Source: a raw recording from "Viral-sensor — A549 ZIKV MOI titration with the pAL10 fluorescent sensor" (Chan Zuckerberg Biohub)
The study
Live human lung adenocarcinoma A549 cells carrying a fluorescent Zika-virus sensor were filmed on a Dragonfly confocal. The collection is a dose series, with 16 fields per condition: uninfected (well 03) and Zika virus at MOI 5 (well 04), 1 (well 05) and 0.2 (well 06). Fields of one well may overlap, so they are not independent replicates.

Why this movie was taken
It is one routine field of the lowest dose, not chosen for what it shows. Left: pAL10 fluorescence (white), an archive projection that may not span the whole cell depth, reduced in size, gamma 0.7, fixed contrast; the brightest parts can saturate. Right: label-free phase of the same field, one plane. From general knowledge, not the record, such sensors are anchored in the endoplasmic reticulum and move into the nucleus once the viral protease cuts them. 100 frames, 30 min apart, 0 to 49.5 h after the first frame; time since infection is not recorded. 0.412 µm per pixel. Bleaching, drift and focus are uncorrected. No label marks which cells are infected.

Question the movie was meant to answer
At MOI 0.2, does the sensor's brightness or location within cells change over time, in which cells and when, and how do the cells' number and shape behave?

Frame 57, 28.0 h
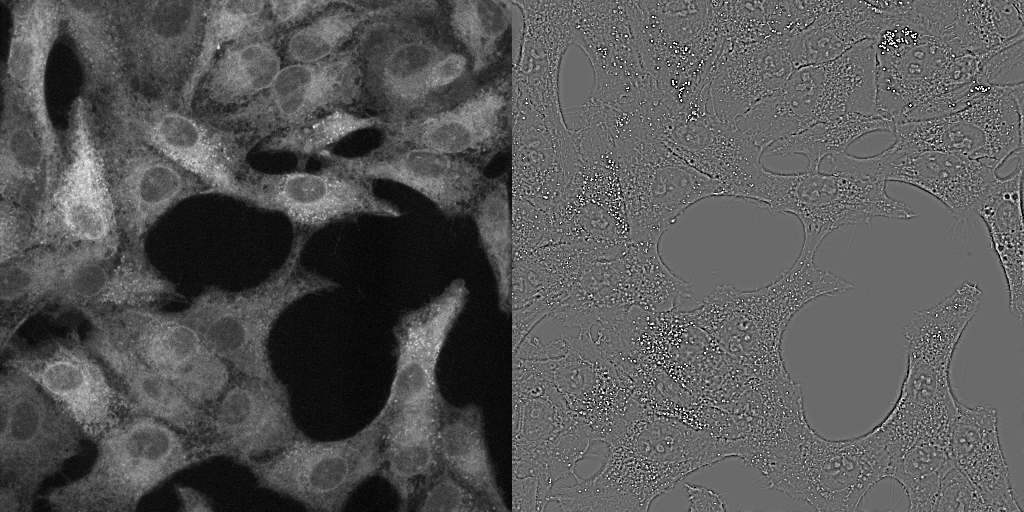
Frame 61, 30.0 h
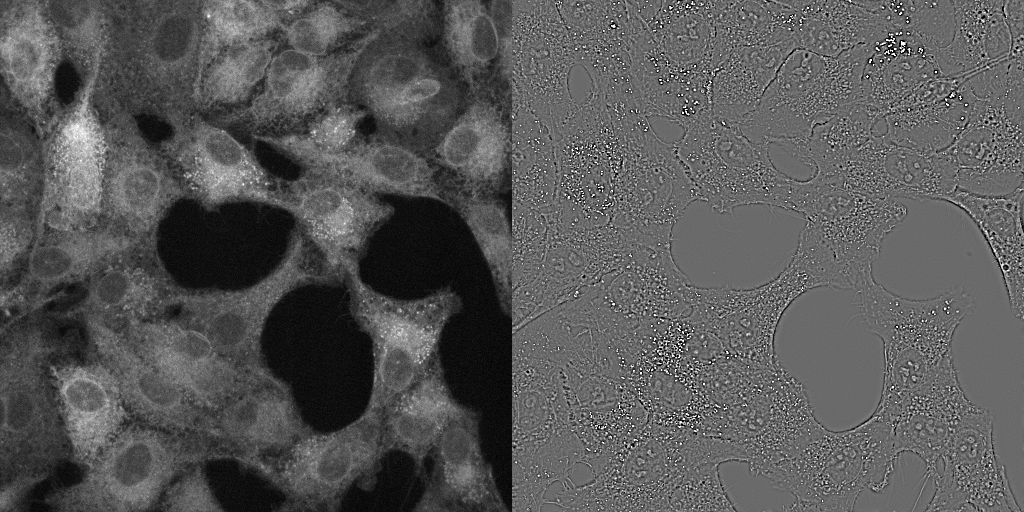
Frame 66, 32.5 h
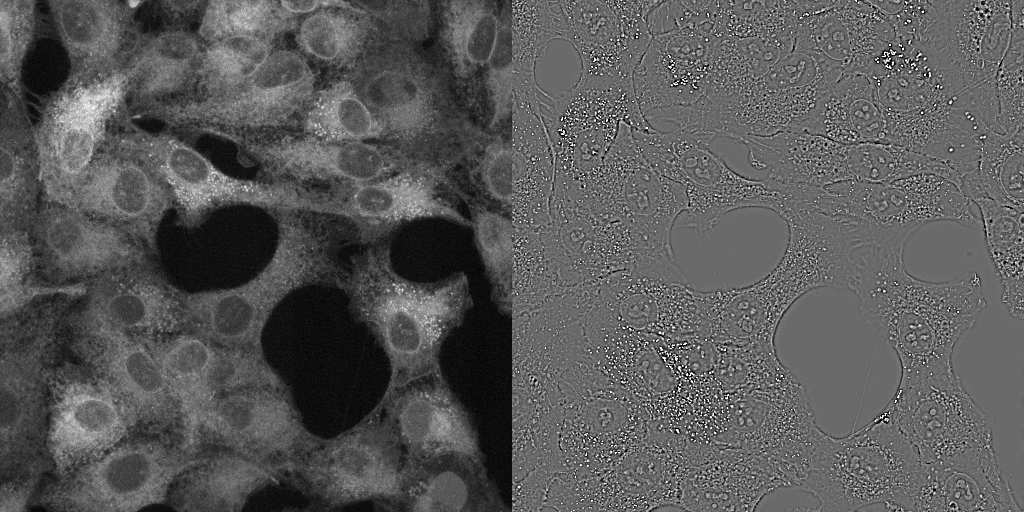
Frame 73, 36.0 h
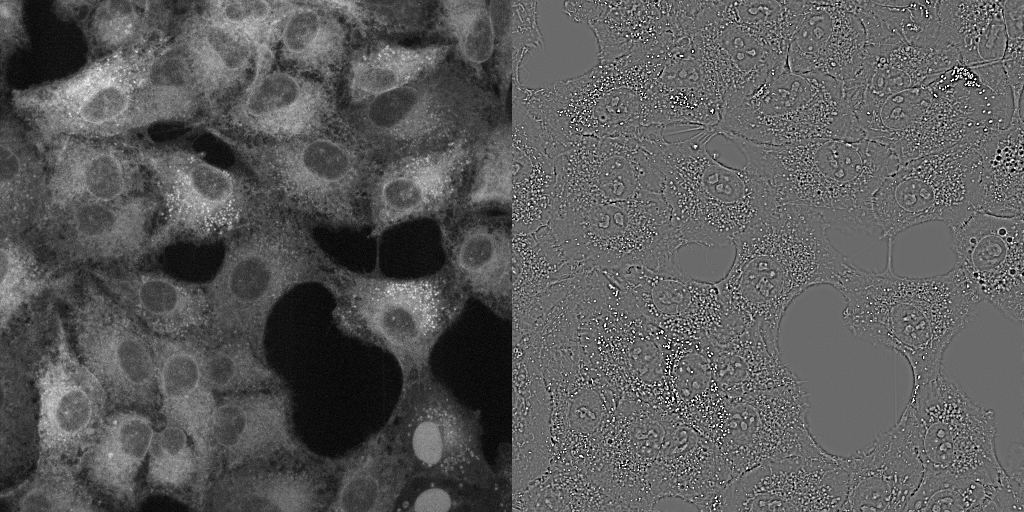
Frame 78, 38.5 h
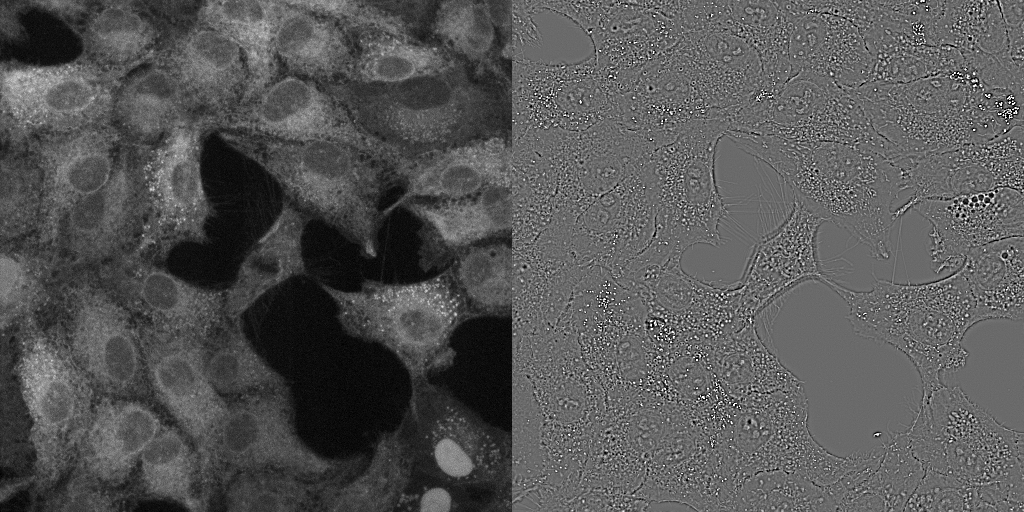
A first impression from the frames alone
Two adjacent cells switch from ER to nuclear sensor within about two hours of each other, after about 31 h without a readout. Seen: the lower nucleus fills from about 31 h and the one above from about 32.5 h. Both end evenly bright over a nearly empty ER, while nuclei around them stay dark. Known: a full Zika cycle normally takes much longer than 1 to 2 h, so the first readout is unlikely to have caused the second. Inference: the cells were infected together by a local burst of progeny, or they are sisters of one infected mother that inherited the same viral load. The sister idea would mean infection passes through mitosis and the protease clock keeps running in both daughters. Divisions seen earlier in the lower right make this possible, but the lineage has not been traced.

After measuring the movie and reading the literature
Two touching cells show Zika readout nearly together
In one lightly Zika-exposed field, two touching lung cancer cells moved a virus-protease sensor into their nuclei within about two hours of each other; whether they are sisters, were infected together, or coincided by chance could not be tested with this film.

What could not be tested comes first. The claim that the two cells share a mother, or were infected together, needs both lineages, a comparison of sisters with unrelated neighbours, and a chance test. Both cells enter across the bottom edge, no overlap with neighbouring fields was established, and no filmed sister pair in the fields opened has two timed readouts. The cause therefore stays open.

What is seen is sound. The sensor leaves the ER for the nucleus when the viral protease cuts it (general knowledge in the record). In 2 of 2 named cells the nucleus-to-ER ratio leaves a baseline near 0.48 and passes 0.7 at frame 65 (lower cell, D) and frame 69 (upper cell, U). Nuclear brightness starts up at frames 64-65 and 66, so the lag is 0.5-2 h. A third cell touching U stays negative. Part of D's ratio jump is a fall in its ER value after it moved, but its nuclear brightness more than doubles. U keeps perinuclear signal for hours, and another field had a readout from about 13 h, so two details of the first reading were too strong. The projection may miss depth, but smooth, persistent nuclei absent from the one uninfected field opened make an artefact unlikely.

Tracking back, D comes from a cell that rounds at frame 46 and respreads at 48, probably a mitosis. A third cell, R2, looks the better sister. U is a separate body 1.7 times brighter than D's disc at frame 47, but reference sisters differ by up to 1.55 times, U lies at a sister-like distance, and D and U are equally bright at frame 51. R2 was last measured before D switched, so its darkness is not informative.

Readouts occurred in 2 of 4 low-dose fields, and at MOI 5 they rose from 0 at frame 22 to 13 at frame 34. D and U are late enough to be second-round, though slow first-round infection is possible. In 002003, 1 probable sister pair switched together, and 1 readout-positive cell divided into two bright daughters, which shows passage through mitosis after readout, not an inherited clock before it. The one filmed division there with a switching daughter lost its sister before the switch.

I put non-sisters (common source or chance, not separable) at 60%, sisters 25%, older kin 10%. The nearest paper opened, PMC9640912, shows the same kind of switch with dengue virus; only this single pair's timing is added.

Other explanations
1. U and D are sisters that inherited one infection, about 25%. For: telophase-like spacing at f47, similar cytoplasm brightness at f51, switch about 8 h after D's birth. In 002003 a bright cell rounds at the top edge (f23-24), two equally bright spindle cells emerge (f25, f28) and both nuclei fill by about f34-36: 1 probable, not filmed-birth, sister pair. Against: R2 fits better as D's sister; U brighter at f47.
2. Older kin such as cousins, about 10%, not testable here. Against kin synchrony in general: in 002003 a cell switching at f26-28 has two neighbouring dark cells (the other filmed sister pair, 2 of 2 still dark at f42); common ancestry with it is not known.
3. D infected U after D's readout, about 3%: 2 h is too short for a full cycle (established knowledge). No bridge or fusion is seen.
4. Artefact, about 2%. The movie is a projection that may not span the cell, so signal above or below a nucleus could look nuclear and ER could be under-sampled. Against: sharp-edged, smooth nuclei that coincide with phase nuclei early on, keep brightening and persist for hours, with 0 filled nuclei in the uninfected field under the strict detector. The 30 min frame step limits the lag, and the field edge (excerpting) hides the births.
Filmed sister pairs do not decide the matter: the one filmed division in 002003 with a daughter that later switched (f26-28) has a sister securely followed only to f22, before that onset. Later likely candidates for it are dark to f58, but their identity is uncertain.

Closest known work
Nearest opened: PMC9640912 (selected passages). ER-anchored flavivirus protease reporter (FlavER), U2OS cells, DENV at MOI 10; nuclear translocation from about 8 h post infection, half-maximum about 14 h (n=23). Same: reporter principle and ER-to-nucleus switch in single cells. Differs: virus, cell line, high synchronised dose; the passages found showed no sister or neighbour timing. Left as new: only one described pair with a 0.5-2 h lag at low dose, cause unknown.
Not opened, leads only: PMC5850402 (fluorescent cell system for real-time Zika infection); PMC4697819 (phage P22 carrier state inherited by one daughter); PMC6146703 (adenovirus genomes distributed to daughters); PMC6418128 (synchronous transcription in uninfected sister cells); PMC5094736 (HIV cell-to-cell spread and earlier onset).

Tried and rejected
Overlap between fields by cross-correlation, raw and high-pass averaged: shifts inconsistent, correlations 0.13 or less in the latter; no positive control, so overlap is unproven rather than excluded.
Lenient blob detector gave many false positives in all fields. The strict one gave 0 in uninfected, 000001 and 001003, and found visible cases in main, 002003 and MOI 5, but missed early dim fills (first hit in main at f70 although filling is visible by f66).
The f20-21 division in the lower right is not D's own birth; whether its daughters are D's or U's forebears is unresolved.
The idea that 002003 shows a discordant filmed sister pair was dropped: the sister was last secure before the onset.
No synchrony statistic was run: too few onsets.

